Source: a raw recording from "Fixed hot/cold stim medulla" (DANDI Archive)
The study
Live larval zebrafish are imaged while the water flowing past them is warmed and cooled, to ask how neurons of the medulla represent hot and cold. Optical planes through the hindbrain are recorded one after another, each during its own run of the same sequence of about 18 min.

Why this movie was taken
It is one plane (index 6) of fish 76, 5 days post fertilisation, nac -/-, Elavl3-H2B:GCaMP6s; it was not chosen for what it shows. The calcium indicator sits in neuronal nuclei: each small spot is a nucleus, brighter when its neuron is active. One grey panel, aimed at the medulla but possibly including neighbouring regions; orientation is not given and the picture may be rotated or mirrored. 171 frames, each a 6.3 s average, 0 to 1068 s; 0.893 µm per pixel. Approximate water temperature: about 25 °C at start; 19 by 78 s; 25 by 105 s; 30 by 162 s; 33 by 215 s; slow drift to 32 by 318 s; 18-19 from 417 to 509 s; 25 from 544 to 627 s; 32 from 663 to 732 s; 26 by 809 s; 18-19 from 926 to 980 s; 28 by 1008 s; 25 by 1051 s; 29.5 at the end. Averaging hides fast events; speckle is photon noise; the focal plane can drift; motion and bleaching are uncorrected; contrast is fixed.

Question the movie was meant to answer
Does nuclear fluorescence change as the water warms or cools, and if so, where and when?

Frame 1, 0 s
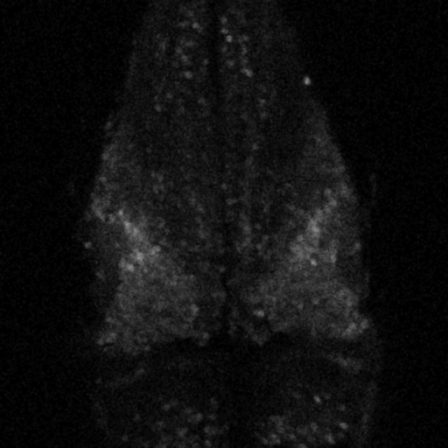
Neurons across the larval hindbrain each report their own activity here, because the H2B tag confines GCaMP6s to the nucleus, where calcium rises after a cell fires. The two halves of the brain meet at a dark midline. The tapering end, with loose rows of nuclei beside the midline, is probably the caudal medulla; the paired, densely packed fields at the wide end are probably cerebellum, and the sparser nuclei across the dark gap probably belong to the midbrain tectum.

In other larval zebrafish work, trigeminal sensory neurons detect skin heating and pass it to the hindbrain, where separate cells follow warmth, cooling or the rate of change and help set swimming. The coming cycles test whether such cells lie in this plane. Nuclear calcium lags spiking and decays over seconds, so this reporter favours sustained responses over brief ones.

At about 25 °C, before the first cooling, most nuclei are dim. Oblique bands on both sides, leading into the dense fields, are brighter, as are scattered single nuclei in the medulla and tectum. A single frame cannot separate ongoing firing from dense packing or strong indicator expression, so this is the baseline against which thermal responses must be judged.

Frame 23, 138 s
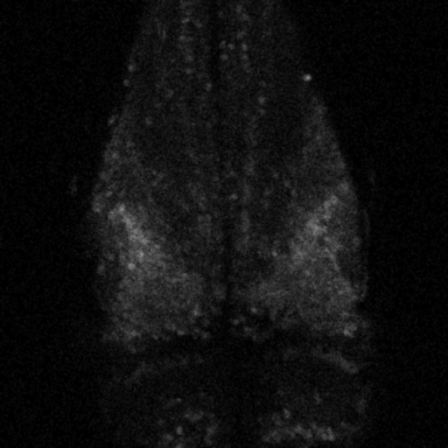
Cooling appears to recruit neurons on both sides of the hindbrain. As the water falls toward 19 °C, nuclei brighten together and peak near 75 s: the caudal medullary rows beside the midline gain about 40%, the oblique bands about 25-30%, and one lateral margin over 70%. Most fall back by 94 s, as the water rewarms. The dense, probably cerebellar fields gain only about 5-20%, so a uniform effect of temperature on the indicator is an unlikely full explanation. These cells could be encoding cold or falling temperature, or following swimming or arousal triggered by it; one cycle cannot separate these.

At 113 s, with the water newly settled near 25 °C, two neighbouring medullary nuclei beside the midline stand out, flicker, and are dim by 138 s. Almost no temperature change accompanies this, which suggests brief, perhaps motor-related events rather than a thermal signal.

By 138 s the water is still about 24.5 °C, with the next warming only starting, so no warm response is expected yet. The bands remain slightly above baseline while the cerebellar fields sit roughly 10-20% below it; bleaching or slight focal drift could explain that small loss.

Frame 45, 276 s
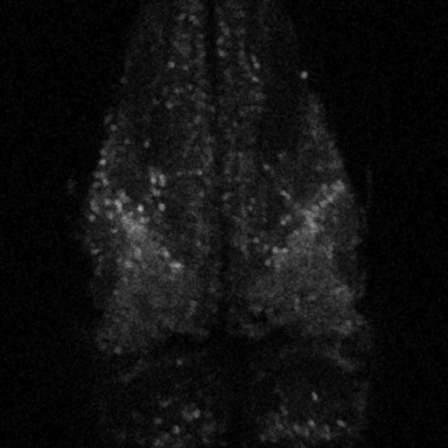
Warm water now recruits hindbrain neurons on both sides, in two stages. At 163 s, as the first warm step reaches 30 °C, only a few isolated nuclei stand out. At 176-182 s, while the water slips back toward 28.5 °C, the medullary rows beside the midline light up, the caudal rows by about 80%, along with small groups farther rostral. From about 207-214 s, during the second step to about 33 °C, more lateral neurons brighten along the oblique bands' medial edges and in a cluster beside one band. Many persist at 276 s, while the most conspicuous midline nuclei have faded.

The medial activity starts after warming has stopped, so it is not simply a signal of rising temperature. Because cooling also engaged these rows, the small fall in temperature could drive them; delayed heat-evoked swimming or arousal is also possible. The lateral activity outlasts the rise, so it probably follows sustained warmth, or a lasting arousal state. In a neighbouring plane of this fish, matching groups on both sides brighten 2.5- to 3-fold in warm water and less in cold, which favours warmth. In other larval zebrafish work, trigeminal heat input drives both transient and sustained hindbrain cells.

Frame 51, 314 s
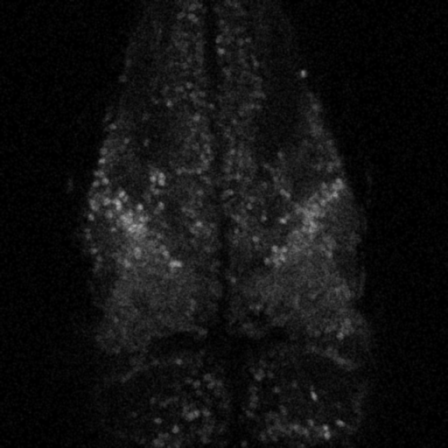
The oblique bands and nearby lateral neurons stay active on both sides while the water remains at about 32-33 °C. Their persistence with almost no temperature change fits a sustained warmth signal or lasting arousal better than a response to the rate of warming. The brightest midline medullary nuclei seen near 182 s do not return as a group, so that activity was probably tied to a brief thermal or motor event.

The small cluster beside one band varies from frame to frame: it weakens at 282-289 s, returns at 295 s, dips at 302 s and is strong again at 314 s. Medial medullary nuclei do the opposite, gaining when the cluster weakens. Such reciprocal alternation without a thermal step suggests tissue shifting between two nearby depths, perhaps with small movements, rather than cells switching on and off. The cluster's own activity is therefore probably sustained.

From 308 s, tectal nuclei near the midline brighten in successive frames, by about 60% at 314 s, while the dense hindbrain fields hardly change. Neighbouring tectal nuclei keep their pattern, so growing tectal activity explains this better than focal drift.

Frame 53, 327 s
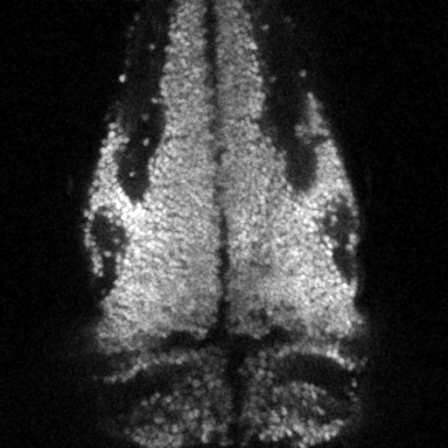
Nearly every neuron in the hindbrain has suddenly loaded its nucleus with calcium, which looks like runaway, seizure-like excitation or a depolarising wave rather than temperature coding. The rise begins unevenly: by 320 s tectal nuclei have made about a quarter of their gain, the lateral cerebellum and rostral medulla about an eighth, and the caudal medulla almost none. By 327 s dense nuclei blaze from caudal medulla to cerebellum on both sides, while many tectal nuclei brighten less. The water has only just begun to cool from about 32 °C, by roughly 1 °C, so no thermal step matches the surge in size.

Neuropil stays dark, the midline keeps its place and the oblique bands lose most of their contrast, so focal drift or a simple gain change explains this poorly. In other larval zebrafish work, heat can provoke seizures; prolonged warmth may have contributed here, but one event cannot show that. The order suggests recruitment from rostral to caudal within seconds. Drug-evoked seizures in larvae also run from front to back (PMC6424556), but a fast depolarising wave could do the same.

The surge also shows that the dim medulla was full of quiet, indicator-bearing neurons, so the bands' earlier brightness probably reflected higher calcium more than denser packing.

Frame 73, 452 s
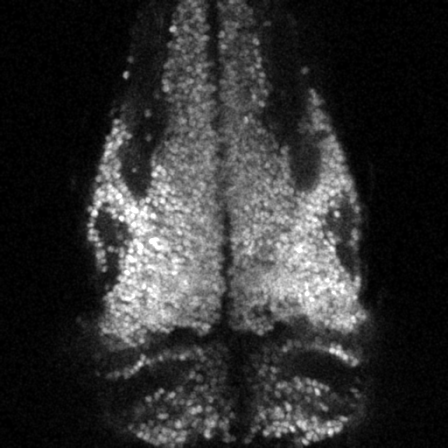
Hindbrain neurons hold their raised nuclear calcium for about two minutes, most of them still gaining while the water cools, and then recover unevenly. Between 327 and 408 s, as the water falls toward 19-20 °C, the oblique bands gain about 10%, and the lateral cerebellum and tectum about 25-30%. Only the caudal medulla fades early, losing about a fifth by 396 s. A general decline begins at about 415-430 s, as the cooling ramp ends; by 452 s the medulla has lost most, the tectum and rostromedial cerebellum least.

Nuclear GCaMP signals halve within seconds after a short burst of spikes (about 2 s for nuclear GCaMP3 in culture, PMC4244806), so the indicator alone cannot make such a plateau. Lasting firing or depolarisation with delayed calcium clearance is likelier, as in spreading depolarisation or a prolonged seizure; the frames cannot separate them.

Cooling did not visibly start recovery. Cold-evoked firing, slower calcium pumps or a brighter indicator in the cold may instead have helped sustain the signal: planes of this fish without a surge also brighten during this ramp. The tissue shifts a few micrometres, but its nuclear pattern is preserved, so focal drift explains little of the dimming.

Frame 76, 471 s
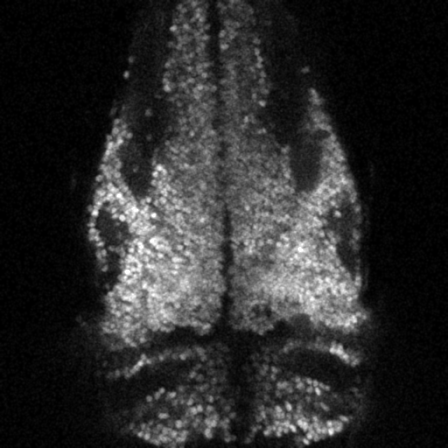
Hindbrain neurons keep clearing their nuclear calcium, and the recovery now reaches the lateral cells that had lagged. From 452 to 471 s the medulla dims smoothly on both sides, and the oblique bands and lateral cerebellar fields lose brightness too, though they still exceed the medial cells. Nuclei fade together in a graded way, as expected if pumps and exchangers are slowly restoring calcium after the surge; a lingering tail of firing could look the same.

The water stays at 18-19 °C, so this decline follows no new thermal step, although cold may be slowing the pumps or quieting the cells. Tectal nuclei hold their brightness better, which argues against bleaching or a general signal loss. Many of the same nuclei, including a bright group beside the lateral neuropil, remain recognisable throughout, so focal drift explains little of this dimming. No distinct cold-responsive group emerges from the falling background.

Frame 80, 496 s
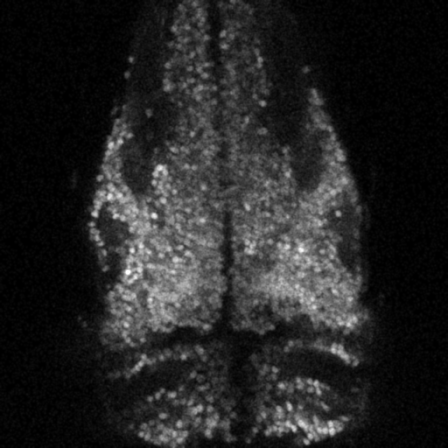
The hindbrain neurons go on clearing calcium, and the surge is giving way to a patchwork of individual cells. Dimming is gradual from 471 to 490 s, in the medulla, oblique bands and cerebellar fields on both sides, with no thermal step as the water holds at 18-19 °C. As neighbours fade, a few nuclei keep their brightness: the small group beside the lateral neuropil, one nucleus near it, and some nuclei in the opposite half. Most were already bright at 471 s, so they are probably clearing calcium slowly or still firing, rather than newly recruited by cold. Tectal nuclei fade less.

By 496 s, fine streaks cross the midline and the lateral neuropil borders soften, suggesting slight tissue movement or focal drift, so small differences in that last frame are weak evidence.

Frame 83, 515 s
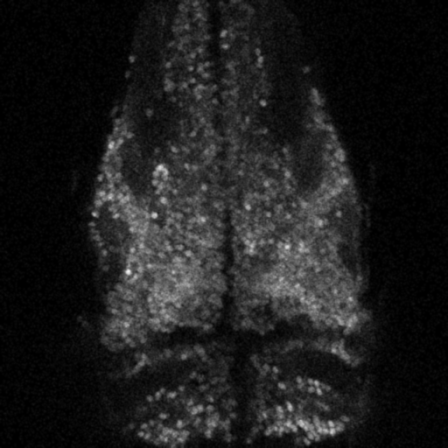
The hindbrain neurons bring their nuclear calcium down faster as the first rewarming begins. The oblique bands and medulla lose about 7% per frame near 500 s but about 14% by 515 s, on both sides and in the cerebellar fields too, while the water rises from 18.4 to about 20 °C. Recovery was already under way in the cold, but this steepening fits a loss of cold-evoked firing, quicker calcium pumping or a dimmer indicator in warmer tissue, added to it.

Against this darker background, the small group beside the lateral neuropil and the single nucleus near it stay bright. Their persistence probably reflects ongoing firing or slow calcium clearance; because they were bright throughout the cold plateau, a sustained cold response is also possible. Elsewhere cells diverge: one bright lateral nucleus outlasts its neighbours, while a prominent nucleus in the opposite half fades by 509 s.

Tectal nuclei now dim as well, the deeper ones by about a fifth since 496 s and the row bordering the dark gap by more than a quarter. They no longer resist the decline as they did in the cold. No warm-recruited group is evident yet.

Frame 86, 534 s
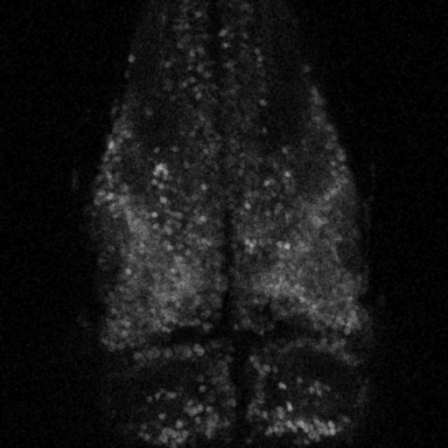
The hindbrain neurons shed their raised calcium faster still as the water rewarms from about 19 °C toward 25 °C. The medulla loses nearly a fifth of its signal per frame at 521-528 s, almost three times its rate late in the cold plateau, and is nearly dark by 534 s between scattered active nuclei. The oblique bands and cerebellar fields dim on both sides too, and the tectum nearly halves between 509 and 534 s. Recovery was already under way, but planes of this fish without a surge also lose a quarter to a third of their signal at this rewarming. Ending cold-driven firing, faster calcium pumps or a dimmer warmed indicator therefore probably contributes.

The small cluster beside the neuropil persists, slightly dimmer, as do a pair of groups in the opposite half, rostral and nearer the midline. Having outlasted the cold plateau, and with the cluster also bright during earlier warmth, these cells are poor candidates for cold-specific coding; continuing activity or high resting signal is likelier. The single nucleus near the cluster and the bright lateral nucleus now fade.

Nuclei rimming one lateral neuropil drop from view by 534 s; their own calcium may have fallen, or slight focal drift may exaggerate the loss.

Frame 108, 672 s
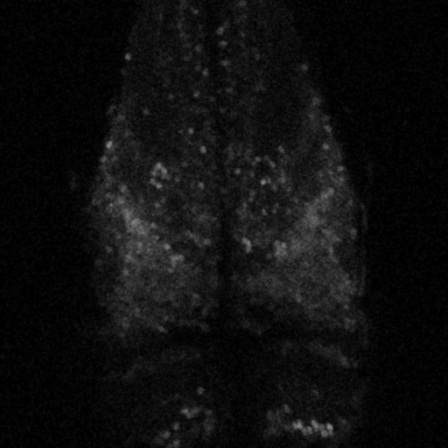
The hindbrain neurons have almost finished clearing the surge's calcium, and later a few cells brighten again as the water warms to about 32 °C. By 547 s, as the water settles near 25 °C, the oblique bands have lost about 95% of their surge gain; from 559 to 647 s the remaining dimming is modest and gradual, the bands staying brightest. Since temperature barely changes until about 627 s, slow recovery, perhaps with some bleaching, explains this better than thermal coding.

By 672 s, the paired rostral groups stand out again, with a few nuclei in the other half and several farther caudal. Similar small groups brightened during the first warming, so heat or movement may have recruited them. However, the pair was also bright at 559-578 s without warming, which argues against heat-specific coding. The caudal midline rows show no comparable return yet.

The tectal row beside the gap and nuclei flanking the tectal midline sharpen by 559 s, then fade gradually until about 620 s while deeper tectal nuclei persist. No sideways shift accompanies the fade, so falling calcium probably explains it at least as well as focal drift. The cluster beside the neuropil stays bright at 25 °C but dims by about 40% by 665 s, so its persistence was probably a slow recovery rather than high resting signal alone.

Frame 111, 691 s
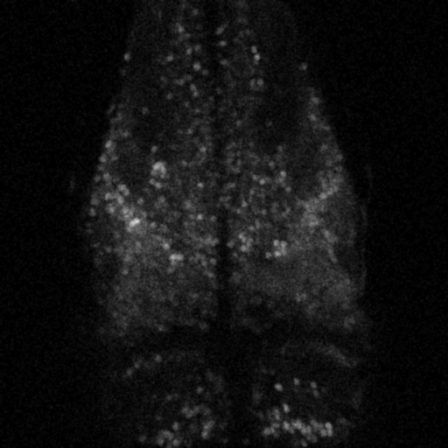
Warm water now recruits hindbrain neurons widely, on both sides and in steps. At 678 s the lateral end of the oblique band nearest the neuropil cluster brightens; by 685 s that band and cells flanking the midline are stronger, and by 691 s many medullary nuclei stand out, including the caudal midline rows. Both bands gain about a quarter overall, but the lateral margin opposite the cluster changes much less.

The water has been near 32 °C since about 663 s, so this growth during a plateau fits slowly building heat drive or heat-evoked swimming better than coding of the warming rate. The caudal rows respond late, well after the water stopped warming, as they did in the first warm period. The dense cerebellar fields change little and nuclei remain individually distinct, so activity has not generalised.

More tectal nuclei also brighten from 685 s, including some bordering the dark gap, and the deeper tectum gains over a third by 691 s. Rising tectal and medullary activity together suggests growing excitability, as tectal brightening did just before the first surge. The cluster's outline changes, so a slight focal shift may account for a small part.

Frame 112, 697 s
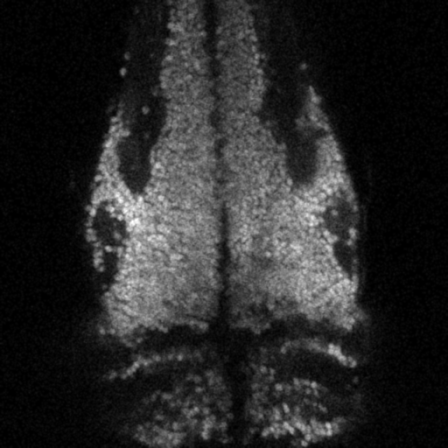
A second surge of calcium floods nearly every hindbrain neuron, again in warm water and without a matching thermal step. Between 691 and 697 s, nuclei from the caudal medulla to the cerebellar fields brighten on both sides, while neuropil stays dark. The neuropil cluster and paired groups almost disappear among their newly bright neighbours. The caudal end of the medulla brightens less than the rostral medulla and bands, and the rostromedial cerebellum least, especially in one half; these cells may be less excitable, or a wave may not have fully reached them. One 6.3 s step cannot separate spread from synchrony.

Both surges came near 32 °C, this one only about 34 s into the plateau, against roughly 100 s after the water first reached 33 °C. That strengthens the case for heat-provoked, seizure-like excitation or spreading depolarisation, though two events cannot prove it. The widespread recruitment at 678-691 s was probably its run-up.

Tectal nuclei rise too, including the row beside the gap, more than threefold in one frame. The row's nuclei were therefore in view but low in calcium before the surge, rather than simply out of focus.

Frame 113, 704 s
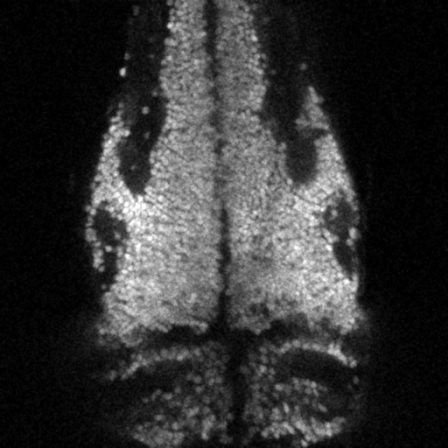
The hindbrain neurons are still loading calcium into their nuclei, so the second surge had not peaked at 697 s. From the caudal medulla to the cerebellar fields, nuclei on both sides brighten further by 704 s, again with the water near 32 °C and no thermal step. Continued firing or depolarisation could drive this; calcium entering the nucleus late and the indicator's slow rise probably also stretch a faster event over two frames.

The rise is widespread but graded. By 697 s the deeper tectum had made about 80% of its gain, the bands and rostral medulla 70-75%, and the caudal end of the medulla less than half; the caudal end now nearly doubles and catches up. This fits recruitment sweeping from rostral to caudal within a few seconds, the same order as in the first surge. The rostromedial cerebellum also lags and stays dimmest, especially in the same half, so weaker excitability or lower indicator there probably adds to its late arrival.

Deeper tectal nuclei gain little more, although the row beside the gap still rises by nearly half. Fine streaks cross the medulla, so slight tissue movement, perhaps from struggling, accompanies the peak.

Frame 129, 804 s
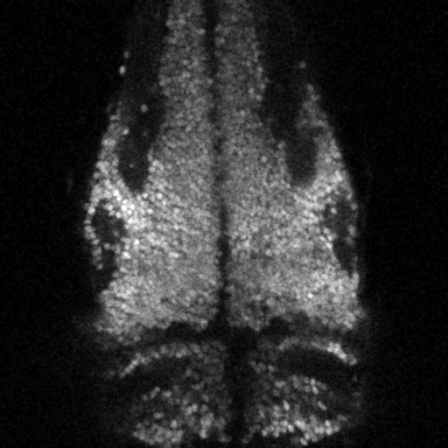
After the second surge the hindbrain neurons recover in two steps, with a long plateau between them. The caudal medulla leads, losing about a third of its signal by 735 s, while the rostral medulla, oblique bands and lateral cerebellum lose only about 5-10%, as the caudal medulla also led after the first surge. That repeated order suggests a regional difference in calcium clearance or residual firing.

This first loss begins while the water is still near 32 °C, so cooling is not needed to start recovery. As the water then cools from 32 toward 26 °C, the decline nearly stops: from about 748 to 798 s most hindbrain regions change by only a few percent. A similar plateau accompanied the cooling ramp after the first surge, so cold-evoked firing, slower calcium pumps or a brighter indicator in the cold may be holding the signal up. By 804 s a few nuclei beside the lateral neuropil stand out.

Deeper tectal nuclei brighten by about 15% during the cooling, and the row beside the gap by about a third, after both had dimmed at 710-735 s. Tectal activity therefore probably responds to falling temperature as well as to the surge.

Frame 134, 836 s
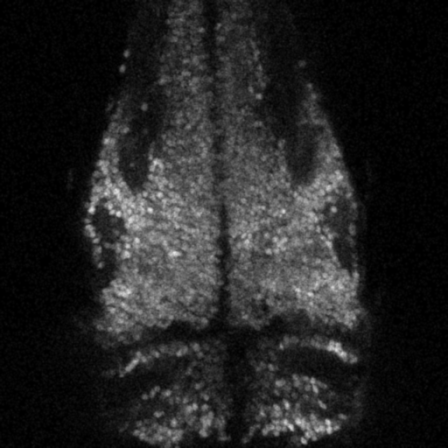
The hindbrain neurons resume clearing the second surge's calcium once the cooling ramp ends, and individual differences re-emerge as the shared signal drains away. From about 804 to 836 s, as the water stops falling quickly and eases down from about 26 °C, the medulla, oblique bands and lateral cerebellar fields each lose about a quarter to a third of their signal on both sides, after nearly a minute of little change. The bands and lateral fields remain ahead of the medulla. The decline after the first surge also set in as a cooling ramp ended, so changing temperature may help hold the signal up, through cold-evoked firing or slowed clearance.

A group at the medial edge of one lateral neuropil, a nucleus between it and the midline, and small groups near the midline in the opposite half hold their signal better than their neighbours. Most were already visible at 804 s, so they probably have high resting signal, slow clearance or continuing firing, rather than new recruitment by cooling. The small groups probably match those prominent before the surge, suggesting the earlier cell-to-cell pattern is returning.

Tectal nuclei hold steady, so bleaching or general signal loss explains little of the hindbrain's decline.

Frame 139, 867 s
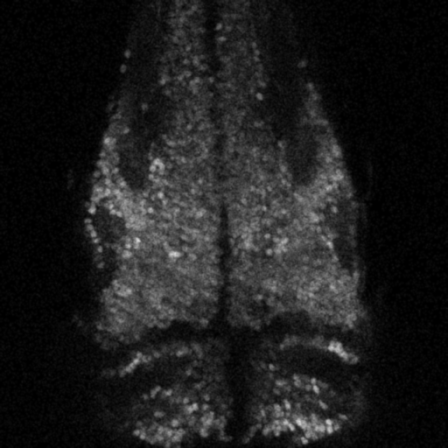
The hindbrain neurons keep clearing the second surge's calcium, and the lateral cerebellum is now catching up with the medulla. Both sides dim in small steps from 836 to 867 s, with no sudden drop or rebound, and the loss per frame shrinks toward the end. The lateral cerebellar fields lose much of their lead, leaving the oblique bands the brightest broad regions. Calcium removal with firing tapering off would explain such a shared, graded decline.

The group at the medial neuropil edge, the bright nucleus nearer the midline and the small groups in the opposite half fade less than their neighbours, so they stand out more without clearly brightening. Scattered caudal medullary nuclei emerge in the same way. This contrast is no evidence of cold recruitment.

About 170 s after the surge began, the tissue has reached roughly the patchwork seen at a similar delay after the first, in warmer water. However, both declines began as a cooling ramp ended, so these two recoveries cannot show that clearance runs independently of temperature. Deeper tectal nuclei stay nearly steady, again arguing against general signal loss.

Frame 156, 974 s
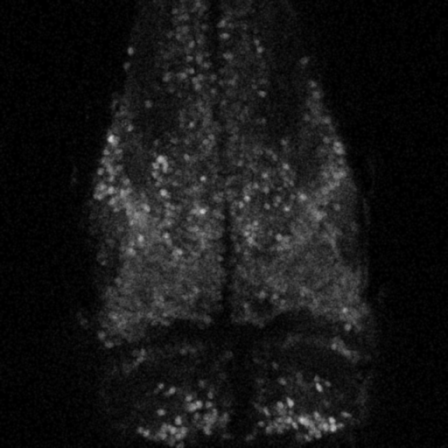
Cooling recruits hindbrain neurons again, reversing the recovery before the shared signal resumes its fall. As the water drops from about 24.5 to 18.6 °C, between about 880 and 924 s, the caudal medullary rows brighten by about 20-25%, one lateral margin by a similar amount and the other by about 10%. The oblique bands and lateral cerebellum rise only a few percent, and the rostromedial cerebellum continues to dim, so residual surge calcium or a uniform indicator effect cannot explain the pattern. The caudal rows and lateral margins also led at the first cold trough, which strengthens the case for cold-evoked firing, although swimming remains possible.

From about 930 s, with the water steady near 18-19 °C, all regions fade, losing roughly a quarter to a third by 974 s. The response therefore probably follows falling temperature or adapts to cold, on top of continuing recovery. Separate nuclei sharpen between the bands as this background falls: a nucleus near the midline persists to 974 s, while a group across from it weakens after about 955 s.

Deeper tectal nuclei dim by about a third too, and the tectal row beside the gap by more than half, so the tectum shares this decline. Slight tissue shift may remove a few cells at the neuropil rims.

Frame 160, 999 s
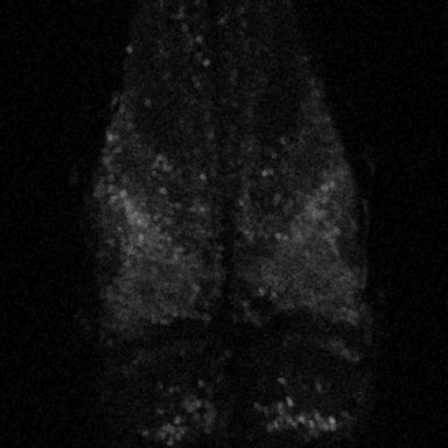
Hindbrain neurons lose their nuclear calcium signal much faster as the water rewarms, suggesting that cold or falling temperature had been driving many of them. Through 980 s, at the end of the cold plateau, the slow fade simply continues. Medullary nuclei then dim sharply from 986 s on both sides, and by 999 s most caudal midline rows and lateral-margin nuclei have faded; the caudal medulla loses about 60% between 974 and 999 s. The cerebellar fields lose nearly half, the oblique bands just over a quarter.

Both earlier rewarmings brought a similar drop, which strengthens the case for cold recruitment. The medulla now fades about three times as fast as it did on the plateau, the same acceleration as at the second rewarming, so residual surge calcium explains it poorly.

Tectal nuclei dim too, by about half, as they also did during rewarming near 515-534 s. A shared fall in arousal, or dimming of the warmed indicator, therefore probably contributes alongside any loss of cold-driven firing. At 999 s, a nucleus brightens beside a persistent one across the midline, and a caudal midline nucleus stands out; one frame cannot establish warming responses.

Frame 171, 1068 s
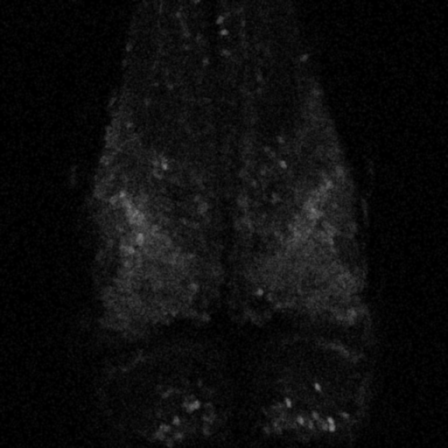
Small groups of medullary neurons fire again on both sides of the midline as the water overshoots to about 28 °C and eases back toward 25 °C, then quieten as it warms again. The ring-like group beside the neuropil and its counterparts across the midline gain bright nuclei from 1011 s and are strongest around 1024-1043 s. At 1043 s, nuclei at the lateral end of the nearby oblique band join them. Most fade by 1055-1068 s as the water climbs to about 29.5 °C.

That timing fits drive by mild cooling, or a delayed response to the overshoot. Because similar groups also brightened during warming, arousal or swimming remains as plausible as cold coding. Two caudal nuclei persist to about 1043 s; by 1068 s, two others nearer the midline stand out instead.

Nuclei at the rostromedial cerebellar edge vanish at 1011 s and reappear by 1055 s, so a temporary focal shift probably exaggerates this rise and fall. The recording ends without a third surge, although the water has not returned to 32 °C.

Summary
Hindbrain neurons in this larva report sustained firing through nuclear GCaMP6s. At 25 °C most were dim, with the oblique bands brightest. Cooling raised the caudal midline rows, bands and lateral margins to a peak near 75 s, and rewarming reversed this. Midline rows lit up at 176-182 s, just after the first warm step, and lateral cells followed from 207-214 s as the water reached 33 °C. Nearly all hindbrain neurons then filled with calcium at 320-327 s, near 32 °C, tectum and rostral hindbrain first, caudal medulla last. The signal held or grew while the water cooled, declined from about 415-430 s, and was about 95% recovered in the bands by 547 s. Renewed warmth recruited scattered cells from 672 s, and a second surge followed at 691-704 s in the same order. Cooling raised the caudal rows and margins again at 880-924 s; they fell steeply at 986-999 s. By 1068 s the dim pattern had largely returned. The surges suggest seizure-like firing or spreading depolarisation, probably heat-promoted, superimposed on weaker thermal responses.

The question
Yes, in part. The best cold candidates are the caudal rows and lateral margins, which brighten during cooling at 30-75 and 880-924 s and drop at every rewarming; the rostromedial cerebellum hardly joins. Warm candidates lie beside the bands at 207-314 and 672-691 s. A neighbouring plane of this fish without surges supports both: its caudal rows rise about 1.5-fold in all three cold periods and dim in warmth, and paired lateral groups rise 2.5- to 3-fold in both warm periods. The largest rises, at 320-327 and 691-704 s, occur in warm water but match no thermal step. Surge recovery masks the middle cold period, tissue shifts by several micrometres, and swimming was not recorded, so coding of temperature cannot be separated from temperature-evoked movement or arousal in single cells.

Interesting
1. Two brain-wide surges arose near 32 °C. Plane 9 of the same fish also surged twice in warm water, at about 220 and 666 s, whereas planes 1 and 4 and another fish heated to 34 °C did not. Heat therefore seems to permit surges without being sufficient; repeated heating or laser exposure may prime them. Here recruitment ran rostral to caudal, as in drug-evoked larval seizures (PMC6424556); in plane 9 the second ran caudal to rostral over more than 10 s, as the calcium wave after cardiac arrest does (PMC5583756). The surges are certain; heat as a promoter is fairly likely. Constant 25 °C at equal laser power, with field potentials and fast imaging, would separate heat, laser effects, seizure and spreading depolarisation.

2. After both surges the signal held while the water cooled, fell once the ramp ended, and during the cold-to-warm steps faded about three times faster. The timing is secure, the cause is not: cold-evoked firing, slowed calcium pumps and indicator brightness are all possible. The caudal medulla led both recoveries. Holding temperature after a surge would test this.

3. The tectal row beside the gap is bright at 452 and 804 s but dim at 0, 672 and 1068 s. It joins the surges, but in the surge-free plane it also brightens two- to fourfold in cold, so it is probably cold-responsive too. Confidence is moderate; volumetric imaging with a calcium-insensitive nuclear marker would test it.

